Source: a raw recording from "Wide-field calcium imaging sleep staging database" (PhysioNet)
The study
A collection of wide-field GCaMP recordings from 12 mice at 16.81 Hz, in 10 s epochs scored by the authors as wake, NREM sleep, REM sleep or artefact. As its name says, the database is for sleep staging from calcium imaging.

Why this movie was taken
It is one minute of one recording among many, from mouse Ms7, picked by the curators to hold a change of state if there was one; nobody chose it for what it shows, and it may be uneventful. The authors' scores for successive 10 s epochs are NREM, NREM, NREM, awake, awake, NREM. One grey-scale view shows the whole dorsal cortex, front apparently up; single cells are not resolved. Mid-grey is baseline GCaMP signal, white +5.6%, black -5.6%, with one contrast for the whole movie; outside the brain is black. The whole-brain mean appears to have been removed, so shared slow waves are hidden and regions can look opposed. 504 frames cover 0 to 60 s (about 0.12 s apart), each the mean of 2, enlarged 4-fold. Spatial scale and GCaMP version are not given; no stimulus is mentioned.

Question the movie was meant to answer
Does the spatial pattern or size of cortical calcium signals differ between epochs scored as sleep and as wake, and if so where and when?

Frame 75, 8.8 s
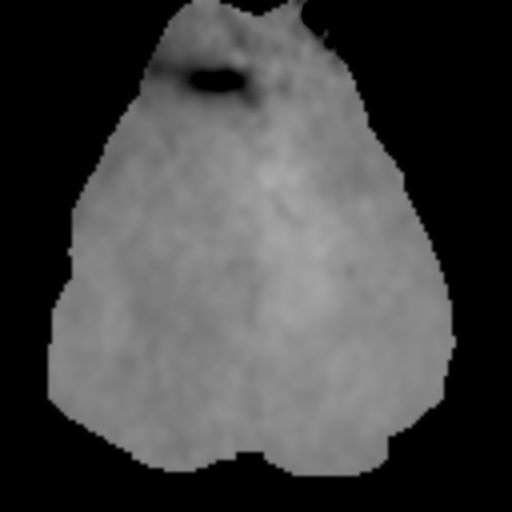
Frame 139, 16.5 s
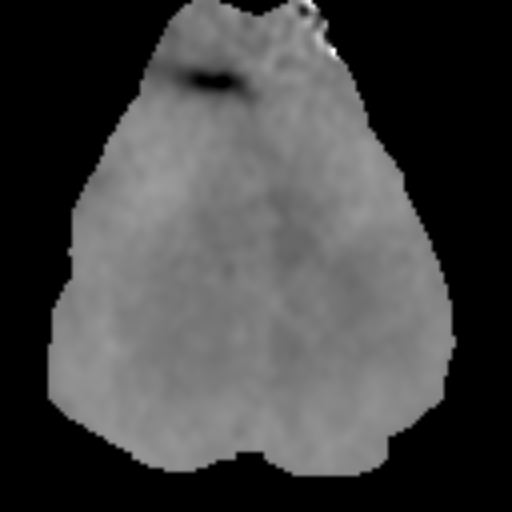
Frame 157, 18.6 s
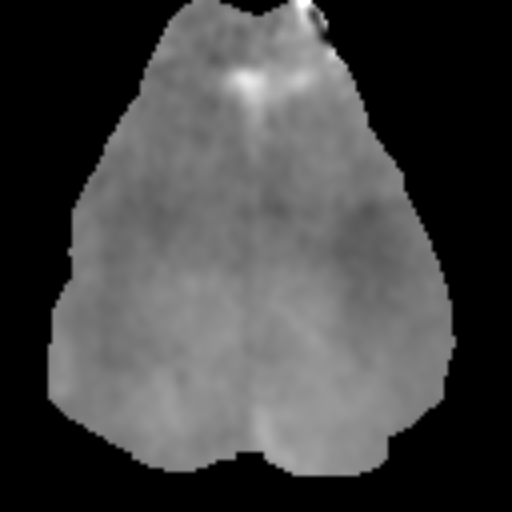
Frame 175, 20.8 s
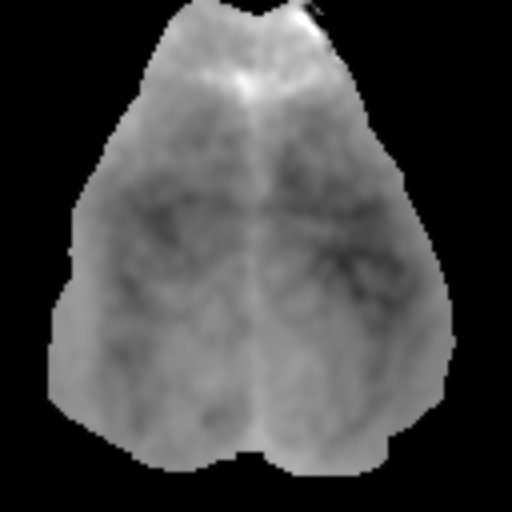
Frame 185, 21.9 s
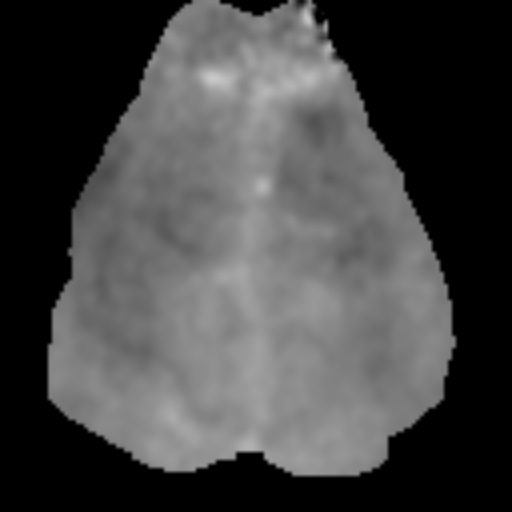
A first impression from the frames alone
Each focal drop is followed within about 1 to 2 s by a broad low in the opposite hemisphere. Seen, by comparing event times: the drop at 8.0 s precedes paired lows at about 10 s, larger opposite the site at 10.3 s. The drop at 41.5 s precedes the opposite low at 42.7 to 43.7 s; 46.0 s precedes 46.6 to 47.8 s; 50.5 s precedes 52.2 to 53.0 s; 54.9 s precedes 55.6 to 56.4 s; 58.1 s precedes the bilateral low that is deeper on that opposite side at 59.9 s. The earlier notes treated the drops and the hemispheric alternation as separate. Inference: the drop may mark one phase of a slow alternation between hemispheres, or may help trigger the later low. A delay of a second or more is far longer than direct callosal conduction, so a slow network or arousal rhythm driving both is likelier. The site is too small to shift the subtracted mean much. Lows are common, so chance order in six events remains a serious rival.

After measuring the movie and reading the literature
Brief one-sided cortical drops ride a left-right swing
In one minute from one mouse, all six brief dips in calcium signal at a small right-sided spot were followed 1 to 2 seconds later by a relative swing towards the right side, but left-sided lows came before the dips as often as after, so the dips look like one moment in a slow left-right swing rather than its trigger.

The decisive ordering test came out against the title. Broad left-sided lows precede six of six drops as well as following six of six, and the later low is the deeper in only two. Late in the movie, 82% of random times are also followed within 2.6 s by a low as deep as the shallowest cited here. The first reader named this as a refutation, and for the claim that drops lead lows it largely is one.

What survives is narrower. Six of six drops are real: a round patch at one fixed right-sided site (parietal or sensorimotor by position, not mapped), 2.4 to 3.7% deep, mostly gone in a quarter of a second. The rest of cortex is quiet at five; the drop at 41.4 s is less clean. From the drop to 1-2 s later, the left-right difference swings towards the right in six of six, with the drop area and drop frames excluded (p 0.002; larger than every shift within the late window). Against the matched window before the drop, this is not significant within the late run (p 0.13). Right motor cortex rises in six of six; the left fall relative to visual cortex is not significant. So the 'opposite low' is at least half an ipsilateral recovery or rebound.

The preferred reading is that drops mark one phase of a temporary left-right alternation near 0.22 Hz, measured over only about five cycles with the drops removed. The opposition is unusual here: site correlation reaches -0.52, while five other movies, three from this mouse, never fall below +0.39. None of the five has the drops, so repetition is untested, and five of the six events belong to one run.

Could processing have made it? Subtracting a common mean cannot create the left-right swing, but it can deepen the left low, and pixel-wise regression could affect both. Averaging two frames and 8-bit display limit the timing of the drop, not a 1-2 s swing. The one-minute excerpt was picked for a state change and gives few events. Imperfect blood correction is a serious rival: the lag suits it and possible overcorrection is acknowledged in PMC5648115, though the swing shows no vessel texture beyond the null. Cause and mechanism are untested, as is the reason the drops are negative.

No source paper was found. The nearest opened work, PMC5604087, describes brief events at a similar rate, but large, positive and bilateral. Left as possibly new is the small one-sided negative event occurring together with hemispheric opposition, in one movie. Reflectance channels and unsubtracted signals from all Ms7 recordings would decide.

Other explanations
(1) Blood-flow response to a focal event, imperfectly corrected (about 0.25). For: 1-2 s is a haemodynamic time scale (established knowledge); the lab's method paper notes possible overcorrection; fine vessel texture is raised at some frames (46.0 and 58.0 s drops, r 0.64 and 0.54). Against: the swing maps do not carry vessel texture beyond the null (|r| 0.02-0.52, null 95th percentile 0.64), and a right-sided decline precedes several drops. A blurred blood signal would escape this test.

(2) Mean removal makes most of the left low (about 0.1 as the whole story). For: left against visual cortex is not significant; right-half +0.36 and left-half -0.32 changes nearly cancel. Against: the left-right difference is immune to a subtracted common mean and swings in 6 of 6. Regression with a pixel-specific gain would not be fully immune.

(3) Chance sampling of a pre-existing rhythm or common lows (about 0.1). For: five of six drops lie in one 17-s run; 82% of late random times are followed by a comparable left low; post-minus-pre tests fail within the window. Against: the swing from drop to 1-2 s exceeds all within-window shifts.

(4) The drop causes the opposite low (about 0.05). For: tighter forward lag. Against: lows before 6 of 6; deeper afterwards in only 2 of 6; no reliable fast event at the mirror site (values -0.21 to +0.25, null percentiles 0.10-0.95), although a faint mirror patch is visible at 50.5 s (frame 425); no significant dose relation.

(5) Motion or lighting (about 0.03). Against: a fixed round site, quiet surroundings in 5 of 6; 41.4 s is less clean.

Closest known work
Nearest opened: PMC5604087 (passages), interictal-like events in GCaMP6 mouse lines, 0.1-0.5 Hz. Same: brief, stereotyped, similar rate. Differs: large increases, nearly always bilaterally symmetric over wide cortex. Left as new: a small, one-sided, negative event occurring with hemispheric opposition.

PMC5550430 (opened, passages): induced focal interictal events. Same: brief stationary focal event. Differs: increases with homotopic co-activation; the authors saw no fluorescence decreases around the epileptiform region.

PMC8343016 (opened, passages): awake seizures; calcium spread to the opposite hemisphere in 8 of 17. Differs: recruitment, not a low.

PMC10097603 (opened, passages): interhemispheric competition in sleeping bearded dragons. Differs: REM sleep, about 20 ms lag, claustrum.

PMC5648115 (opened, passages): correction and global regression; bears on the artefact rivals.

PMC11934222 (abstract opening only): anticorrelated neurons in rat NREM sleep, not hemispheres.

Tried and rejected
Order (drops lead lows): not supported; lows before 6 of 6. Left low deeper after than before: 2 of 6. Left low relative to visual cortex: not significant. Left motor fall: p 0.12; visual cortex fall p 0.12. Mirror local low within the late window: p 0.13 (one-sided). Global flash sparing the site: unlikely for 5 drops, open at 41.4 s. Mirror fast event: not reliable. Polarity from rise/decay skew: inconsistent between movies. Dose relation: not significant. The late rise in left-right SD in a check (0.38 to 0.64) included the drops; outside the drop area it vanishes (0.44 both). Vessel texture in the swing: within null. One search refused at the limit.

